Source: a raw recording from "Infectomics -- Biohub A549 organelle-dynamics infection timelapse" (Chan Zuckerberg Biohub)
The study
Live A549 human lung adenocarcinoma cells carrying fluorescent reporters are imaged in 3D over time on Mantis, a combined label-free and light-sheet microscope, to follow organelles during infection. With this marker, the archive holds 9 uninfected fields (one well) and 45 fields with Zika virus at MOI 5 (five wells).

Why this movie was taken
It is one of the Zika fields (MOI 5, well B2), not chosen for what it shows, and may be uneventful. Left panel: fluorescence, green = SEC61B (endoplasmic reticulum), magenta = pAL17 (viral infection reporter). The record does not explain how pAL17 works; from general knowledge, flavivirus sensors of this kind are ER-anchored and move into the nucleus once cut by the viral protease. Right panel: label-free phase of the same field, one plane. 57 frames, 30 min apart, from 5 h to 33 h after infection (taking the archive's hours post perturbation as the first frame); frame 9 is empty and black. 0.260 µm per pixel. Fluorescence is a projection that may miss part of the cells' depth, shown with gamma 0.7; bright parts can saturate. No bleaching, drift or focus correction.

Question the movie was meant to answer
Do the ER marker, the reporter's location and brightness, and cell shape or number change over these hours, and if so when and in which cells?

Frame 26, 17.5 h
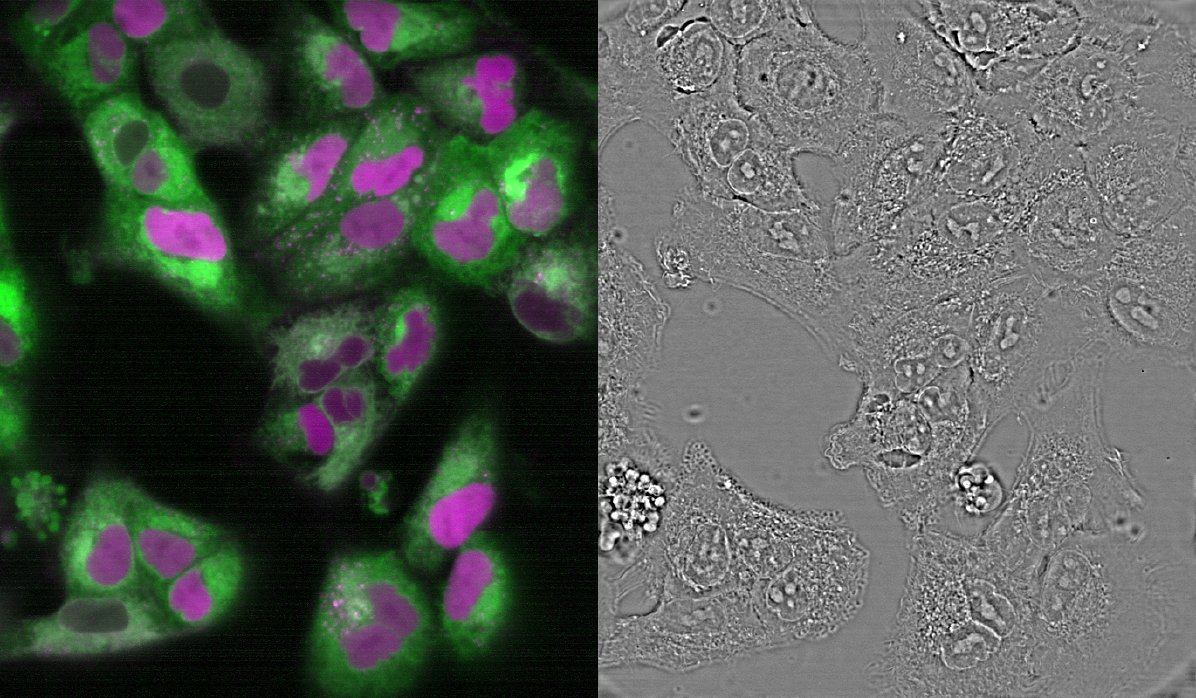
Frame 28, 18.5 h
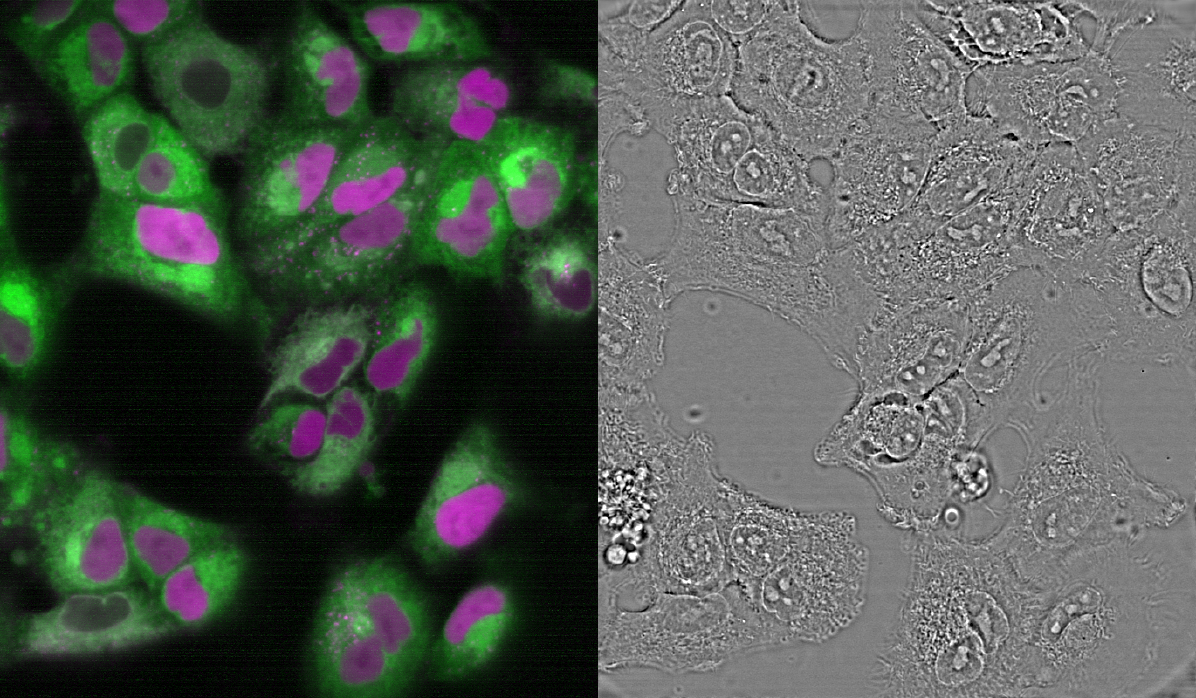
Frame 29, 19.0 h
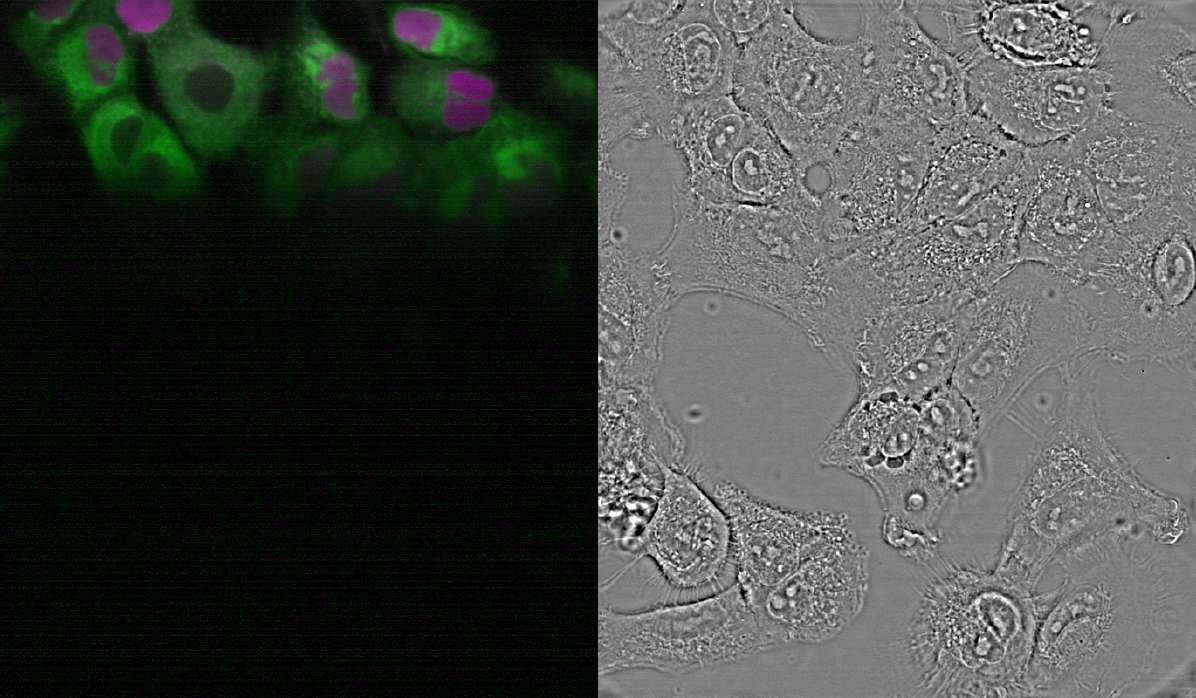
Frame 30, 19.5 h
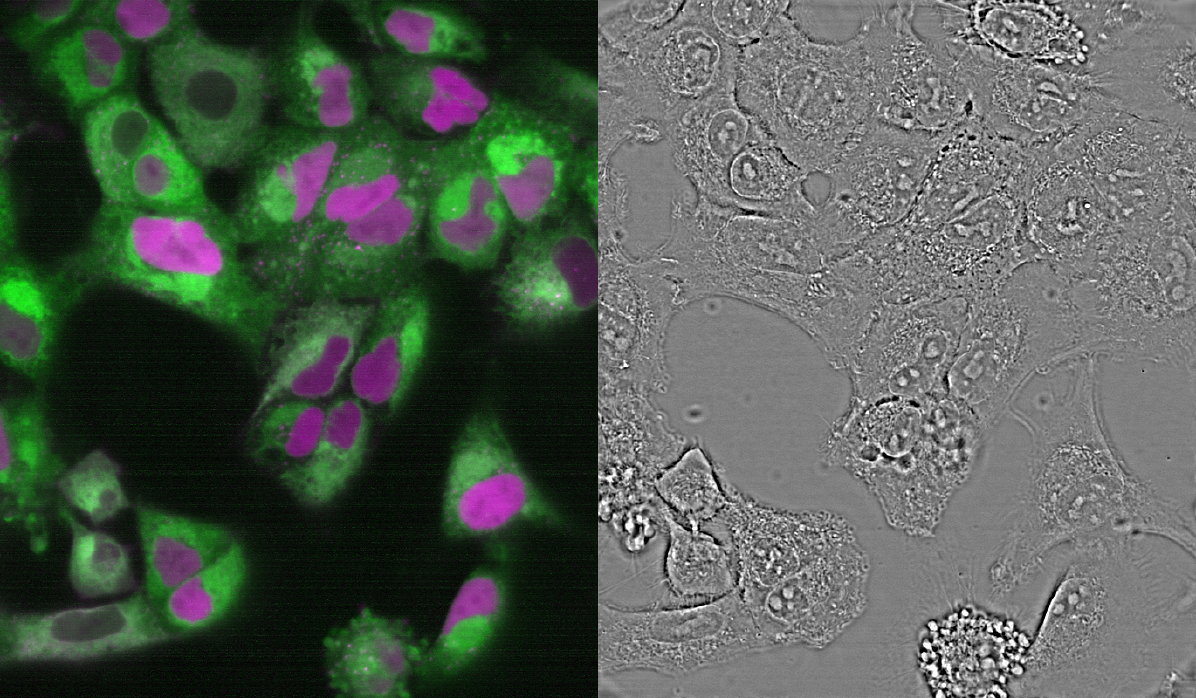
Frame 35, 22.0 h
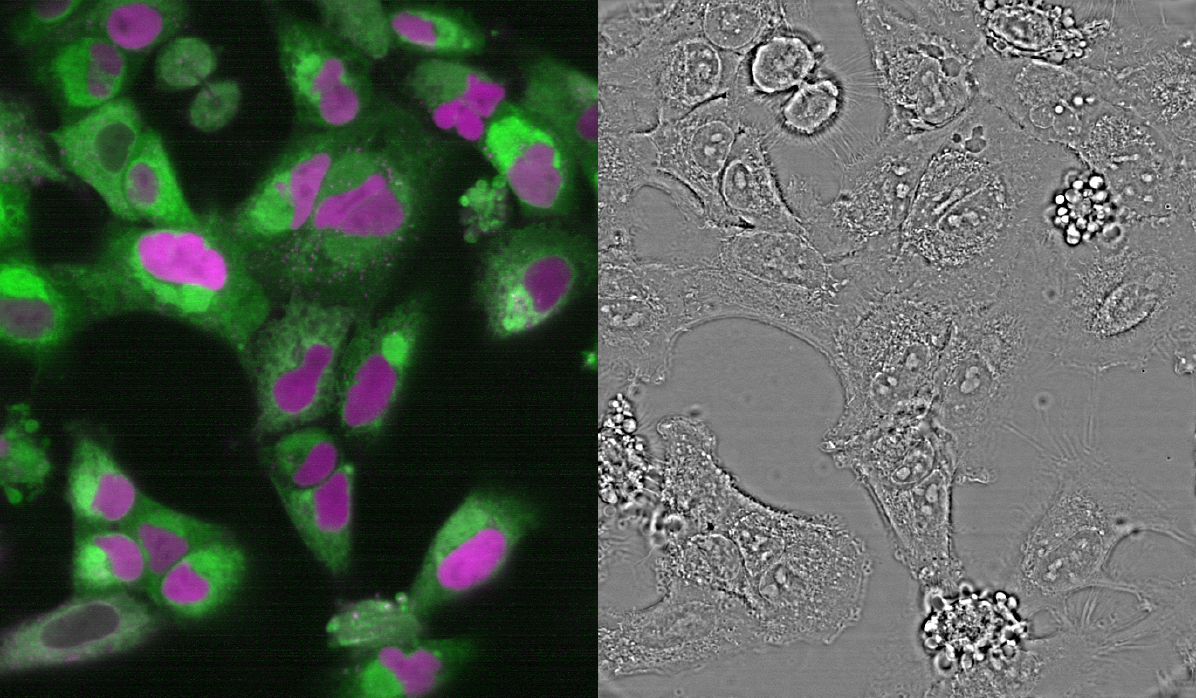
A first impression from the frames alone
An intact-looking nucleus loses pAL17 about two hours before the cell blebs, while a second ER patch pinches it. Seen: at 19.5 h the nucleus is clearly pAL17-positive and lies between a large SEC61B mass and a smaller patch on its opposite side. By 20.0 h its pAL17 has dropped sharply and by 21.0 h it is faint, yet the SEC61B rim, nuclear outline and cell shape persist until 21.5 h. Blebs appear at 22.0 h. Adjacent nuclei keep their signal, so an imaging failure is unlikely. Inference: a soluble nuclear protein escaped while a membrane protein stayed. Possible causes are nuclear envelope rupture under the ER masses, failed nuclear import or leaky pores, reporter degradation, or plasma membrane leakage. Each would be a different early step towards death, and none is explained by apoptosis that starts only at 22 h.

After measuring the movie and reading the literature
Nucleus leaks infection reporter before one cell dies
In one of seven dying cells that could be followed in a Zika-treated field, a fluorescent protein held in the nucleus spread into the cytoplasm about three hours before the cell broke into blebs, while the nucleus still had its outline; what opened the nucleus is untested.

What cannot be settled comes first. Rupture, leaky pores, failed import and early apoptosis cannot be told apart here: raw 3D stacks, a rupture marker and a caspase reporter are not available. Total reporter in the projected cell was also not conserved; it fell by about half, and had begun falling before the leak.

What is seen is one cell. By its presumed design, the reporter is cut loose from the ER in infected cells and gathers in the nucleus. Here it left again before death. From 17.5 to 18.5 h the nucleus was 13-16 times brighter than the cytoplasm; at 19.5 h 6 times, at 20.0 h 2.4 times, then about 2 until blebs appeared at 22.0 h. Cytoplasm brightened about 2.4-fold as the nucleus dimmed 3-fold. The nuclear outline in SEC61B and the nucleoli in phase survive to 21.5 h. The start is hidden by a failed fluorescence frame at 19.0 h, and the cell was compacting.

Could the projection produce this? A nucleus leaving the imaged depth would not brighten the cytoplasm or leave SEC61B in the nucleus unchanged. The neighbour lost about 20%, so common fading is a small part. Compaction may add a little to the cytoplasmic rise. Projection can, however, distort totals, so how much reporter was truly lost is unknown.

Among deaths readable in this movie, leak came hours before blebbing in 1 of 7: five others in the strips (frames 19, 36, 37, 47 and 48) and one in a check (frame 36) kept nuclear reporter until the last frames before blebbing. These were picked by a detector and by eye, not a full census; a death spanning the failed frame is left out. In four other Zika movies I found no second case.

Squeezing by ER masses is weak as a cause: the nucleus was indented hours earlier without leaking, and the neighbour with a larger mass kept its reporter until it blebbed. One B4 cell lost and partly regained nuclear reporter without dividing or blebbing, but its cytoplasm readings are mixed and abortive mitosis is open. A candidate in A4 proved to be mitosis. The single control is a weak test.

The nearest opened paper reports nucleoporin loss in Zika infection in fixed Huh-7 cells. A reporter of the same design is described as gaining nuclear signal. Limited searches found no live nuclear leak in Zika-infected cells. What is left as new is a well-measured single-cell sequence, probably ordinary early-death loss of the nuclear barrier; a specific role for infection is untested.

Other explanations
1. Rupture forced by ER masses: about 20%. For: patches on both sides of the nucleus. Against: the indentation lasted hours beforehand, and the neighbour with a larger mass kept nuclear pAL17 until it blebbed at frame 49. No force or rupture site was measured.
2. Mitotic breakdown or abortive mitosis: about 7%. Against: nucleoli and pinched outline persist 2 h. A division in A4 (frames 35-42) shows the look-alike, but there nucleoli vanish and two nuclei follow.
3. Failed import with passive exit: about 10%; not separable from leaky pores here.
4. Degradation or plasma membrane leakage: the falling total says one may contribute. Alone, under 10%, since neither raises cytoplasmic signal.
5. Focus, fading, projection or the failed frame 29: about 5% as sole cause. Light stress at that failure is an unexcluded trigger.

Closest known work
Nearest opened: PMC7354628 (passages): in DENV and ZIKV infection, NS2B3 is implicated in nucleoporin cleavage (ZIKV at 24 h: TPR, Nup153, Nup98 reduced). Same: a Zika effect on the nuclear barrier at similar hours. Differs: Huh-7 cells, blots and fixed cells. Left as new: one live cell in which a soluble nuclear reporter spreads out hours before blebbing.
PMC9640912 (passages): FlavER, an ER-anchored NLS reporter with ER marker, filmed for 20 h in DENV-infected U2OS. Same design; reports nuclear gain and ER growth; passages read do not report later loss.
PMC10754076 (passages): Zika ER clusters converge near the nucleus. Accounts for the ER masses; no nuclear leak in passages read.
PMC10476967 (abstract only): caspases degrade nucleoporins and demolish pores in apoptosis; the ordinary mechanism, not Zika.
PMC13761373 (abstract only): NLS-GFP imaging of nuclear blebs and ruptures, uninfected.
PMC12336820 (abstract only): flavivirus protease reporter determinants.

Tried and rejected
Phase-texture death detector: too many false blobs. First nuclear-drop detector printed nothing. The second found the main cell but was swamped by migration. The third, reviewed by eye, recovers the main cell and divisions but missed the B4 cell. The A4 loss and recovery first looked like a reversible rupture; phase shows mitosis. A cell in A3 fading at frames 39-45 was already rounded and was not counted.

